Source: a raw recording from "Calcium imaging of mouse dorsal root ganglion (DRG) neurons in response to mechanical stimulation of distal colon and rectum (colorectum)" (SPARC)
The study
The authors keep mouse colorectum connected to its dorsal root ganglia (DRGs, T12 to S1) ex vivo in 32–34 °C Krebs solution, stimulate the colorectum mechanically and then chemically, and image the ganglia to ask which neurons are sensitive to what and where they lie.

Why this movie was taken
It is one of many recordings, not chosen for what it shows. It films an L5 ganglion of mouse 20200828 (zymosan group). VGLUT2 sensory neurons express GCaMP6f, brighter when calcium rises; widefield. The stimulus, read from the file name, is probably graded colorectal distension (15 to 60 mmHg); onset times are not recorded. Only a small share of a ganglion's neurons serve the colon. Left: fluorescence as deposited, reduced in size. Right: same field, aligned, each spot's rise over baseline relative to its surroundings (black none, white 6%), lightly smoothed in space and time. It hides field-wide changes; focus shifts, movement or drifting debris can light it up, and rings or crescents during shifts are probably dust. One frame in 6 of 979 was kept (164 frames), so brief events can be missed. No time stamps or scale; complete recordings of this series last about 30–35 s.

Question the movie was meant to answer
Does calcium change in any neurons of this ganglion during the recording, and if so which, when and how?

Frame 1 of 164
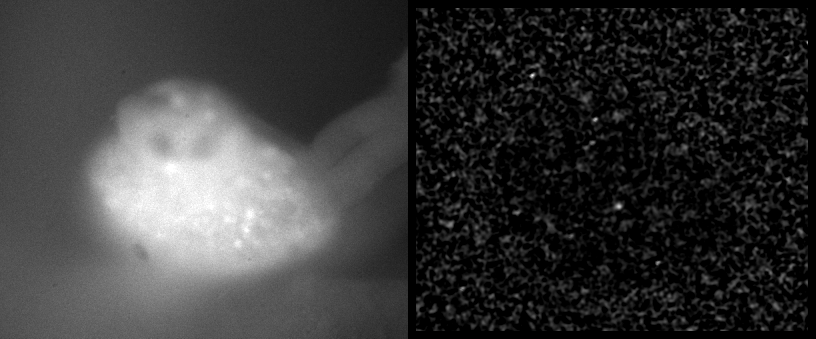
The L5 dorsal root ganglion holds the cell bodies of sensory neurons, each with one axon branch reaching a peripheral target and another entering the spinal cord. Its rounded mass of somata tapers into a paler, fibrous trunk carrying their axons; which end is central cannot be told here. In colonic afferents, stretch of the gut wall opens mechanosensitive channels in the endings, and spikes that reach the soma open voltage-gated calcium channels there. GCaMP6f in the VGLUT2 neurons reports that calcium entry, so distension, if that is the stimulus, should pick out the few somata wired to the colon, with low- and high-threshold afferents probably joining at different pressures.

For now the ganglion looks mostly at rest. A group of somata near the trunk end already stands out in raw fluorescence, but steady brightness can reflect more indicator, shallower position or higher resting calcium, not firing. The rise map is mostly noise, except for one compact, roughly soma-sized spot beside that group. This could be a neuron with raised calcium, perhaps spontaneously active, but one frame cannot separate that from movement or debris. A second small spot lies off the tissue edge, so it cannot be a ganglion neuron.

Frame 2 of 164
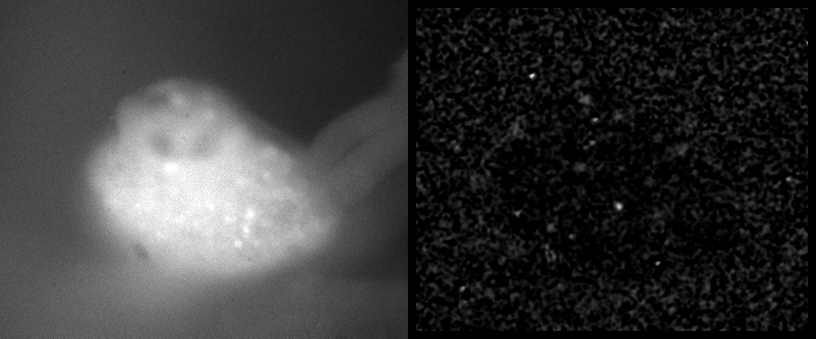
No new neuron is recruited over this step, which lasts about 0.2 s if this recording has the usual length. The compact spot near the bright somata persists at the same place and strength, so it is not single-frame noise. A spike burst's calcium would barely clear from a soma in this time, so persistence alone does not establish firing.

The site itself favours a neuron: a small bright cell lies under the spot in raw fluorescence. The spot off the tissue and another near the lower margin, which also persist, lie on or close to dark specks and are probably dust. A raised indicator signal in a soma that fired just before the recording began would fit, though slight movement of a bright cell could also light it up. A fainter, broader patch, closer to a soma in shape, overlies a bright cell at the ganglion's far end, but it was already weakly present. The calmer background probably reflects the smoothing at the recording's start, not a fall in neuronal calcium.

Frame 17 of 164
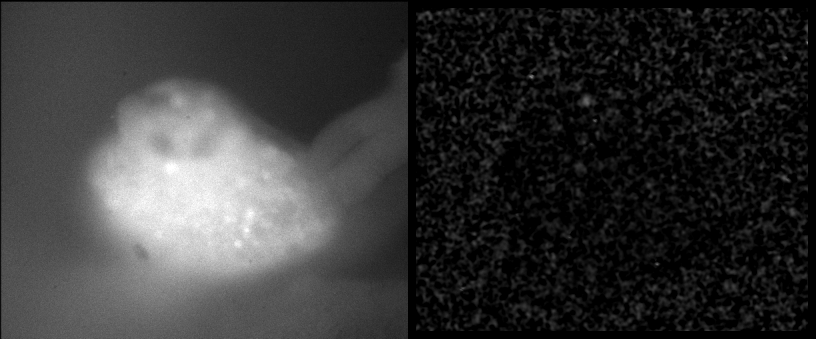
One neuron is clearing a calcium load over these roughly 3 s (assuming the usual length), so the ganglion is not wholly silent. The compact rise near the bright somata falls smoothly, by half in about a second, and only a faint trace is left now. It stays in place while it fades, and the fall is also present in raw fluorescence: about 2.5% at the start, decaying with a time constant near 3 s. Pumps and buffers emptying a soma after a burst that ended before or as the recording began would look like this. The off-tissue dust spot also weakens, but it first holds steady for about a second, so shared movement explains the neuron's decline poorly.

A second soma probably fires once. About halfway through, a weak, soma-sized rise appears abruptly just inside the ganglion's lower edge, opposite the trunk, over a small bright cell, and fades within about a second. One or a few spikes would suffice.

The patch over the bright cell at the far end flickers around a low level without an onset, so it could be mild calcium fluctuation or a bright cell moving slightly in focus.

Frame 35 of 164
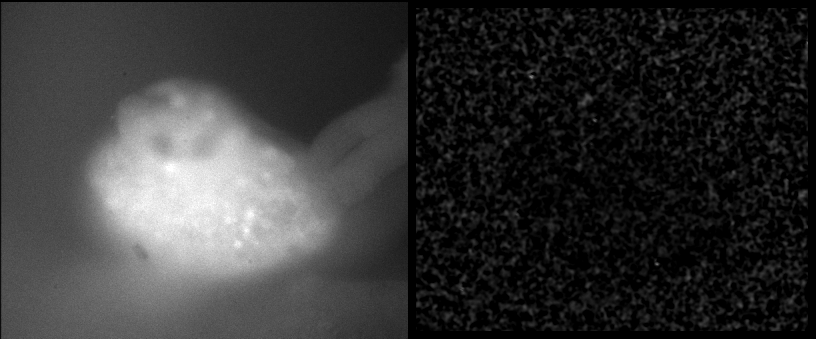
The ganglion stays nearly quiet over roughly another 3.5 s (assuming the usual length). The soma that was clearing calcium near the bright group reaches baseline within the first second or so and does not fire again. The soma inside the lower edge gives another weak, abrupt rise about 0.5 s before the end, fading already. Returning at the same place makes sparse spiking there more likely, although so small a rise stays uncertain alone.

No soma holds a rise for seconds, but that does not exclude a colonic afferent. In this type of preparation colorectal afferents near threshold generate only a few spikes during a stimulus lasting seconds, and GCaMP6f signals can separate spikes at up to 4 Hz [PMC6513768]. Pressure may also be below threshold or not yet applied.

The patch over the bright cell at the far end waxes and wanes but never quite disappears. It has no sharp onset, so a slow change in that cell's calcium or slight focus drift fits better than spikes.

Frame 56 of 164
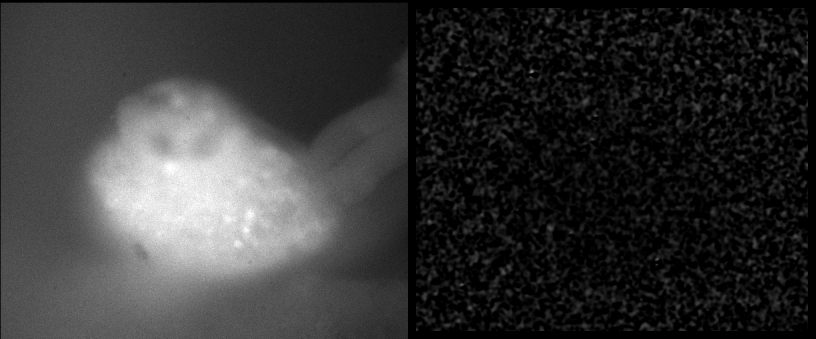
One neuron is now probably firing brief bursts, while the ganglion shows no sustained response over these roughly 4 s (assuming the usual length). The soma just inside the lower edge, opposite the trunk, lights up more strongly than before. Its calcium rises within about a second, in what look like two quick steps, late in the interval. It then declines, but about half remains 0.6 s after the peak. Spikes letting calcium in faster than pumps and buffers remove it, then stopping, would give this sharp rise and slower fall. That suits spontaneous firing or a phasic afferent better than tonic discharge. An elongated dark body lies nearby but not on the cell, and the rise keeps its round shape and place, so drifting debris is a weaker explanation.

The dust spot over a dark speck below the bright somata returns earlier together with the off-tissue spot, as a slight movement would make them do. The far-end cell's patch still flickers weakly without a clear onset.

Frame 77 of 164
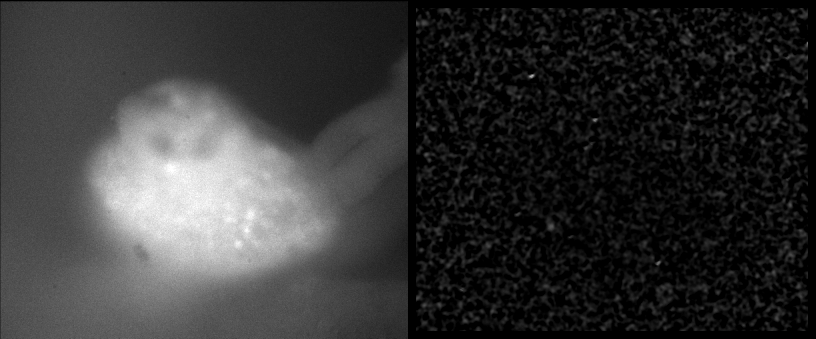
The neuron inside the lower edge keeps firing in brief, separate bursts, while no other soma holds a rise over about 4 s (assuming the usual length). After the last load has half cleared, its calcium jumps again about 0.8 s into the interval, almost as high as before. It decays over about a second into noise, and then jumps a third time just before the end, more weakly. The repeated sharp rise, slower fall and fixed position are what intermittent spikes followed by pumping and buffering would produce.

Dust spots also strengthen at the end, off the tissue and over dark specks on the upper ganglion and below the bright somata. However, over the interval their changes do not follow the neuron's timing, so movement explains its transients poorly. The cause of the firing stays open: spontaneous discharge, or a sparse response to a stimulus whose timing is unknown. No group of somata brightens together, as a broad response would require.

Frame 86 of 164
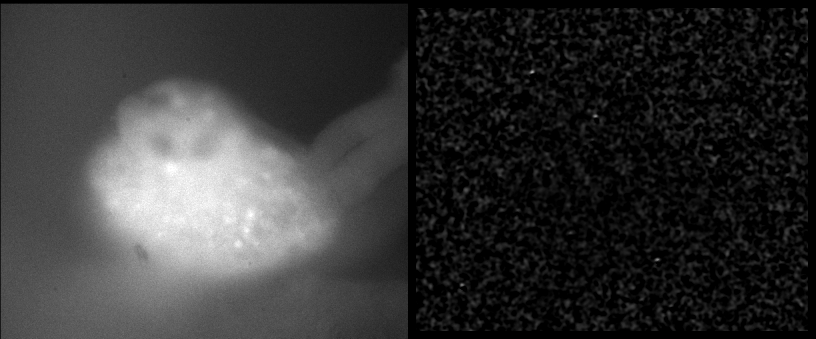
The lower-edge neuron falls silent again, and no other soma shows a calcium response over about 2 s (assuming the usual length). Its last rise halves within about 0.4 s and sinks into noise within about a second. That speed suits a small load after one or a few spikes: in this type of preparation, somatic GCaMP6f signals recover fast enough to separate spikes at up to 4 Hz [PMC6513768]. The off-tissue spot strengthens after the neuron has gone, so the two do not share one movement.

Late in the interval the tissue probably shifts slightly. The spots off the tissue, on the upper ganglion and below the bright somata all move the same way relative to the aligned ganglion, which neurons embedded in it could not do. This strengthens the dust reading for all three. The lower-edge soma shows no rise at the moment of the shift, which further separates its transients from movement.

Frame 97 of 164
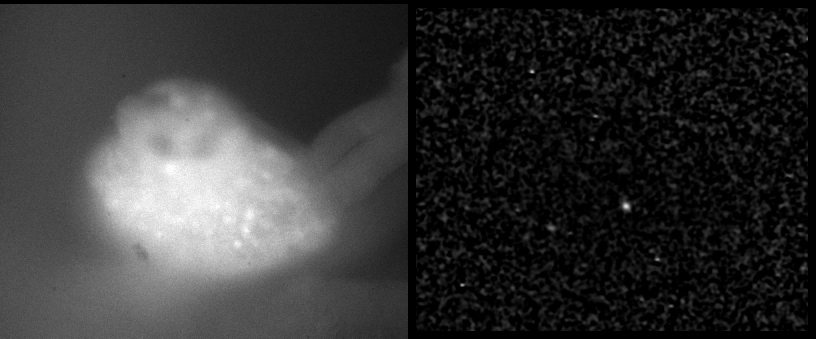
A second neuron has now probably begun to fire repeatedly, giving the strongest calcium rise so far. A compact, soma-sized spot emerges at the edge of the bright somata group, on the side toward the ganglion's middle. It climbs over about 1.4 s (assuming the usual length) in two quick steps with a pause between them, reaching about 3% in raw fluorescence. Such a staircase suits successive groups of spikes arriving faster than the soma can clear calcium. The dust spots barely change meanwhile, no dark speck is evident at this site, and the neighbouring bright somata show no matching rise, so movement is a weaker explanation. This could be a colonic afferent crossing its pressure threshold, but without an onset time spontaneous firing is equally open.

The lower-edge neuron fires twice in the same interval, once early, just before the new rise starts, and once more strongly about 0.4 s before the end, close to the new cell's second step. This overlap might reflect a shared drive, but the lower-edge neuron has also fired before without the other.

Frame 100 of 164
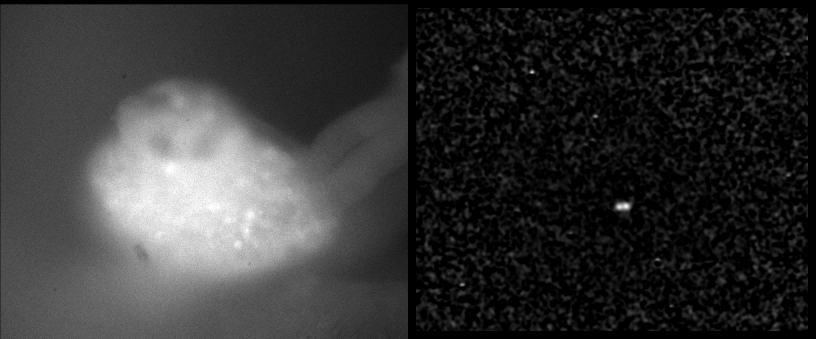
A further neuron, directly beside the first, has probably begun to fire. The first soma, at the edge of the bright group, holds its calcium rise over about 0.6 s (assuming the usual length), levelling off rather than climbing further. A second compact rise then appears against its side facing the ganglion's middle and, within about 0.4 s, nearly matches it. It sits on the bright soma that was already losing calcium when the recording began, so this is probably the same neuron firing again. The first spot stays in place and the dust spots barely change, so a passing particle or shared movement explains this poorly.

If these are two cells, they may be afferents with slightly different thresholds for the same stimulus, or unrelated spontaneous firers. In mice with an inflamed colon, satellite glia around different ganglion neurons become more strongly coupled by gap junctions [PMC4602093], which could link neighbours, but the delay alone cannot show that here.

The lower-edge neuron clears its last load meanwhile and adds no new burst, so it does not simply follow the pair.

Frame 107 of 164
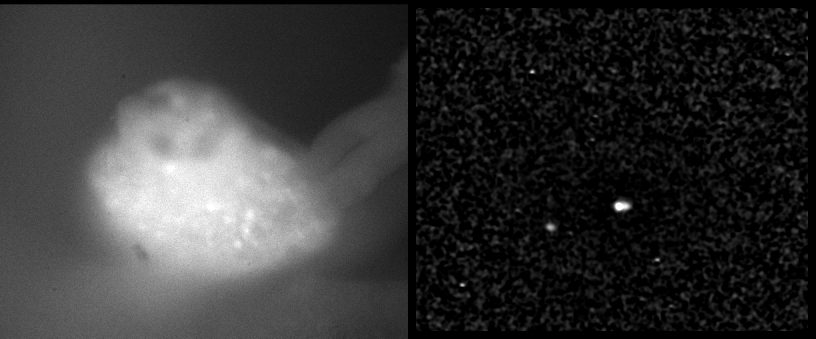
The second neuron keeps gaining calcium and overtakes its neighbour, so the pair behaves like repeatedly firing cells rather than brief flickers. Its rise, on the side facing the ganglion's middle, passes the first within about 0.2 s (assuming the usual length) and grows for roughly another half second. It then stays level at about 4% in raw fluorescence, so the plateau is not only the display ceiling: calcium entry and removal are probably near balance. The first soma remains raised, so calcium has not simply moved from one cell to the other. The different time courses favour two somata, probably with different firing rates or calcium entry per spike. A held rise would suit tonic discharge during distension, but slow clearance after a burst could still account for it.

The lower-edge neuron fires twice more, at about 0.4 s and 1.2 s into the interval, with the second load adding to what is left of the first and giving its largest rise so far. Its bursts have come closer together since the pair became active. That reopens a shared drive, such as rising pressure, but chance overlap is not excluded.

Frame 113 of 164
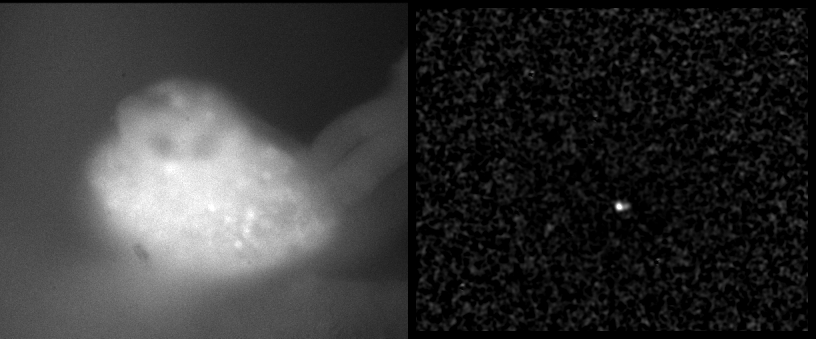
Both neurons of the pair have now begun to lose calcium, so their firing has probably slowed or stopped and the pumps and buffers are gaining on entry. Over about 1.2 s (assuming the usual length), the first soma, at the edge of the bright group, fades to a dim shoulder. Its neighbour shrinks more gradually but still stands clearly above baseline. These unequal declines further support two cells, the second perhaps with a larger calcium load, slower clearance or some continued spiking. Steady tonic discharge at the earlier rate now looks less likely. An adapting afferent, falling pressure or the end of a spontaneous burst would all fit.

The lower-edge neuron adds no new burst and loses its load over the same second or so, with a small remainder still present now. All three active somata thus decline together, which a drive ending could explain, as could coincidence. The decline starts while the dust spots are still clear, which favours calcium over movement. At the end the dust spots nearly vanish too, so a slight shift may contribute to the last dimming, but not to the earlier decline.

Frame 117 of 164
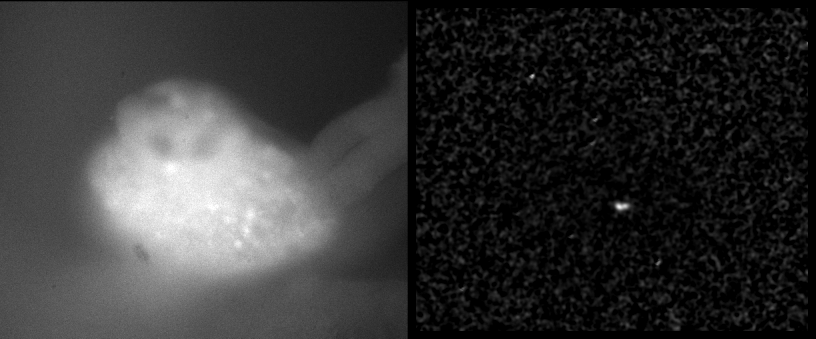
The first neuron of the pair, at the edge of the bright somata group, has probably fired again, so its earlier decline was a pause or slowing rather than the end of its activity. Its calcium is lowest, only a faint shoulder, about 0.4 s into the interval (assuming the usual length). It then climbs within the next 0.4 s to roughly three quarters of its neighbour's level, while the neighbour's own rise shrinks steadily. This reversal within the pair further supports two somata with separate spike trains, and it fits poorly with one shared calcium pool or a single drive simply ending. Irregular discharge during maintained distension, a new pressure step or spontaneous bursting would all fit.

The dust spots off the tissue and below the bright somata return as well, so a slight shift may contribute. However, the same reversal is present in raw fluorescence after the tissue is realigned, which makes movement alone less likely. The lower-edge neuron finishes clearing its last load and stays silent, so it does not share this renewed rise.

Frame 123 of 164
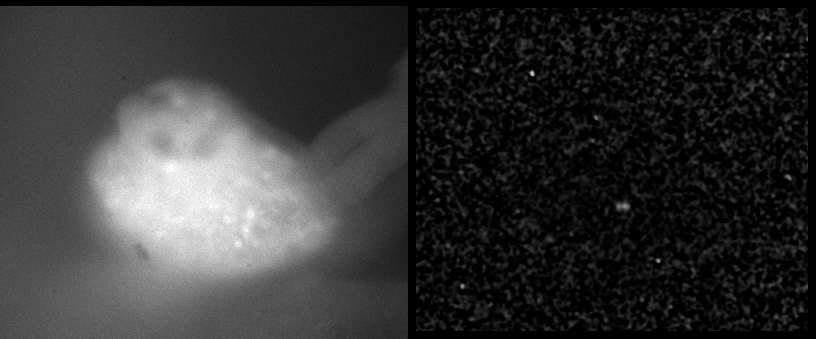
The neurons of the pair are losing calcium again, but not in the same way. Over about 1.2 s (assuming the usual length), the neighbour facing the ganglion's middle starts clearly stronger and falls smoothly to about half. Its firing has therefore probably stopped or become sparse, leaving pumps and buffers to clear the load. The first soma dips and partly recovers before easing again, so a few more spikes probably top it up, and by the end it matches or slightly exceeds its neighbour. Both remain above baseline as two separate lobes, which again favours two somata with separate spike trains over one shared calcium pool. Adaptation, a pressure release or the end of a spontaneous burst would all fit.

Late in the interval, the spots off the tissue and below the bright somata move relative to the aligned ganglion, while the pair stays in place. This supports the pair being embedded cells and the spots being dust, although a focus change may add to the last dimming. The lower-edge neuron shows no clear rise, and no other soma joins.

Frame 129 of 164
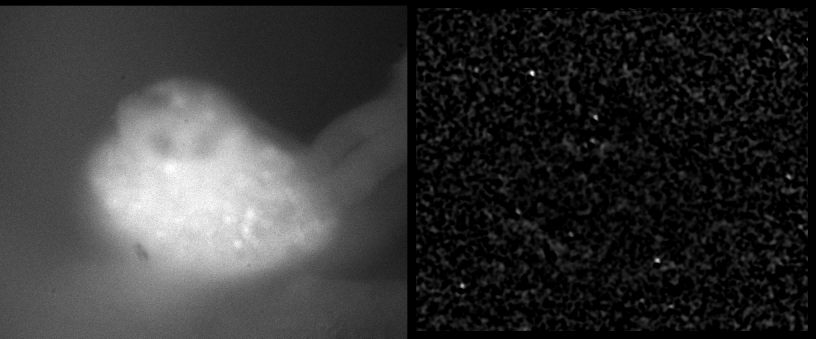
The pair is emptying its last calcium, so firing has probably stopped or become too sparse to keep the somata loaded. The two cells do not finish together. The first soma, beside the bright group, falls from about a third of its peak to the noise within roughly 0.6 s (assuming the usual length). Its neighbour continues the slow decline it has followed for about 3 s and still leaves a faint trace above background now. This again fits two somata with separate loads, cleared by pumps and buffers. The end of a spontaneous burst, adaptation or a pressure release would all fit.

A focus or position change may have hastened the first soma's loss, because the dust spots strengthen and faint streaks with tiny points appear along the ganglion's lower side, too thin for somata. It cannot explain the neighbour's decline, which began well before and shows no sudden break. No other soma shows a convincing rise, and the lower-edge neuron stays silent.

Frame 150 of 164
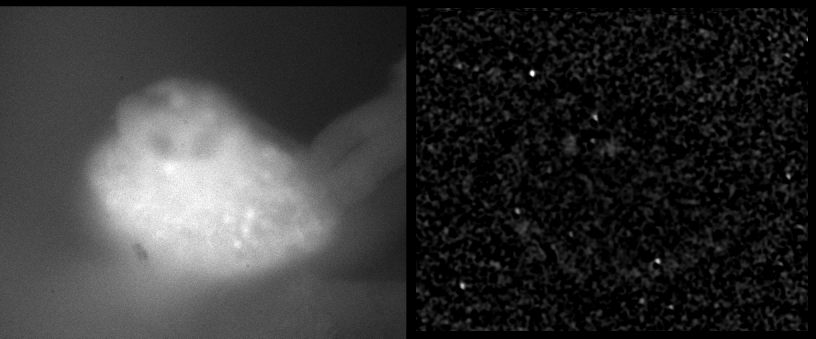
The lower-edge neuron fires again after about 5 s of silence, while the pair stays quiet. Over about 4 s (assuming the usual length), its soma brightens abruptly about 0.5 s into the interval, decays, then brightens more strongly around the middle and decays over about a second. The second rise is compact, round and on the same spot as before, with the same sharp rise and slower fall, so brief spike bursts remain the best explanation. Nearby streaks make the first, weaker rise less certain. With the pair inactive, this neuron evidently does not need the pair's drive, which favours independent firing.

The pair's second soma loses its last trace early, and neither cell recovers, so their firing has probably stopped or become sparse. Adaptation, a pressure release or the end of a spontaneous burst would all fit.

Two faint, broad patches slowly strengthen on the upper ganglion, but they overlie its two dark, weakly fluorescent areas rather than bright somata. Light spreading in from neighbouring tissue during a slight focus change probably explains them better than neurons firing. The dust spots stay strong and the weak streaks along the lower margin persist, so the displacement has probably not reversed.

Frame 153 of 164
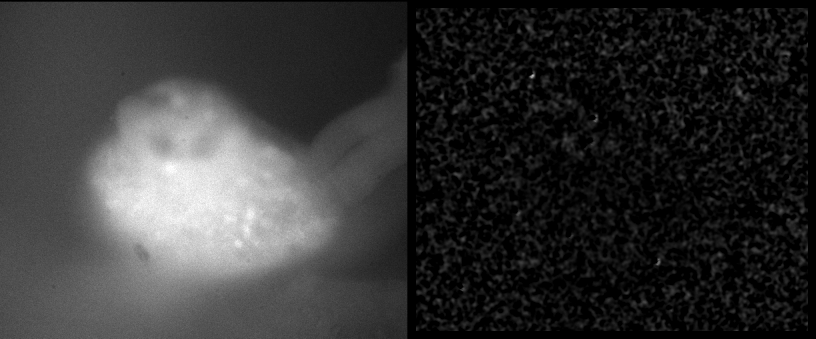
The neurons stay quiet over about 0.6 s (assuming the usual length), while the tissue abruptly shifts partway through, probably undoing much of the displacement I suspected earlier. Between one frame and the next, the dust spots shrink to thin crescents, the streaks along the ganglion's lower side vanish, and the broad patches over its dark areas weaken to near noise. Separate neurons would not all lose calcium together with debris off the tissue, so this strengthens the reading of those patches as movement or focus effects.

The step also gives a modest test of the active pair. If displacement alone had hidden a continuing calcium rise, the pair might have reappeared now, but neither soma does. Their firing has therefore more probably stopped or become sparse, although the focus may not have returned exactly to where it was. The lower-edge candidate shows no rise either, and no new soma is recruited.

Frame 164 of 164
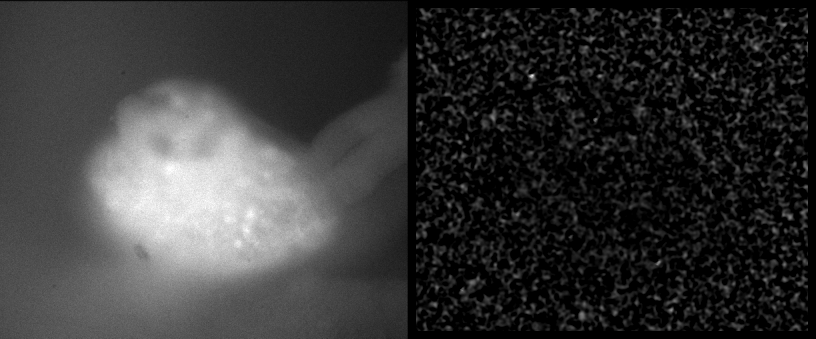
The ganglion ends the recording quiet: over the last 2 s or so (assuming the usual length), neither neuron of the pair clearly regains its calcium rise, the lower-edge neuron stays silent, and no other soma joins. The coarser flicker in the last frame covers the area off the tissue as much as the ganglion, so it is probably the smoothing running out of frames, not neurons firing. The dust spots stay small, with no return of the earlier streaks or patches. The pair's continued silence while the tissue is fairly still further supports firing that has stopped or become sparse.

Across the movie, calcium therefore probably changes in three neurons. Two neighbours at the edge of the bright group carried large, slow rises in the second half, varied unequally for several seconds and then faded; the one nearer the ganglion's middle was also clearing a load at the start. The third, inside the lower edge, fired brief, irregular bursts for most of the recording. They may be colonic afferents or spontaneously active cells; without pressure timing, the movie cannot decide.

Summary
Each sensory neuron in this L5 ganglion sends an axon to a peripheral target. Spikes reaching its soma admit calcium, which GCaMP6f reports until pumps and buffers clear it. Assuming the usual 30–35 s length, most neurons stayed quiet, but three somata probably did not.

Two are immediate neighbours beside the bright group. The one nearer the ganglion's middle (the second neuron) began the recording with raised calcium, which decayed with a time constant near 3 s. The other (the first neuron) began rising at about 18 s, and the second fired again from about 20 s. Both rose by about 4% in raw fluorescence and varied unequally, with a partial recovery of the first near 23 s. The first faded by about 25 s and the second by about 26 s.

The third, inside the lower edge, gave at least ten brief, sharp rises of about 1–3%, each fading within about a second. They came at irregular gaps from about 2 s to 28 s, closest together near 17–21 s.

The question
Yes, probably: calcium changes in three neurons. Frame 1 shows the second neuron raised, frame 100 both neighbours, frame 123 both weaker and frame 164 neither. Frames 53, 61, 107 and 141 show lower-edge bursts.

All three rises keep their place in the aligned tissue and do not follow the movements that make dust spots jump. The second and lower-edge neurons lie on small bright cells, whereas most dust lies on dark specks. Movement is therefore a weak explanation.

Whether distension caused any of this stays open. In an earlier study with a similar preparation, only 7 of 791 colorectal afferents lay in L5, and all seven were high-threshold [PMC6513768], so these cells could well serve other targets.

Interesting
1. The second neuron's site is active twice here, and the same place shows a similar slow rise in a sister recording of this ganglion, much earlier after its start (about 8 s, not 20 s) and without a clear rise in its neighbour at that time. Recurrent bursts not tied to the recording's start would fit, as would a stimulus applied at different times. Confidence is fairly high for a recurrently active cell and low for the cause. Long recordings with logged pressure and unstimulated periods, then silencing the colonic nerves, would separate these.

2. The lower-edge neuron's bursts draw closer together (about 3 s apart, then under 1 s) as the pair becomes active, then stop for about 5 s as it fades. A shared drive such as rising pressure could do this. However, it also fires before and after the pair, so independent spontaneous firing is at least as likely. Repeated pressure steps would show whether the coincidence recurs.

3. Two active somata lie side by side. They might share a target, be linked through satellite glia, whose gap-junction coupling increases in ganglia of mice with an inflamed colon [PMC4602093], or adjoin by chance. I am fairly confident of two sites but not of any link. Paired recording with and without gap-junction blockers would test coupling, and retrograde tracing from the colon would test a shared target.

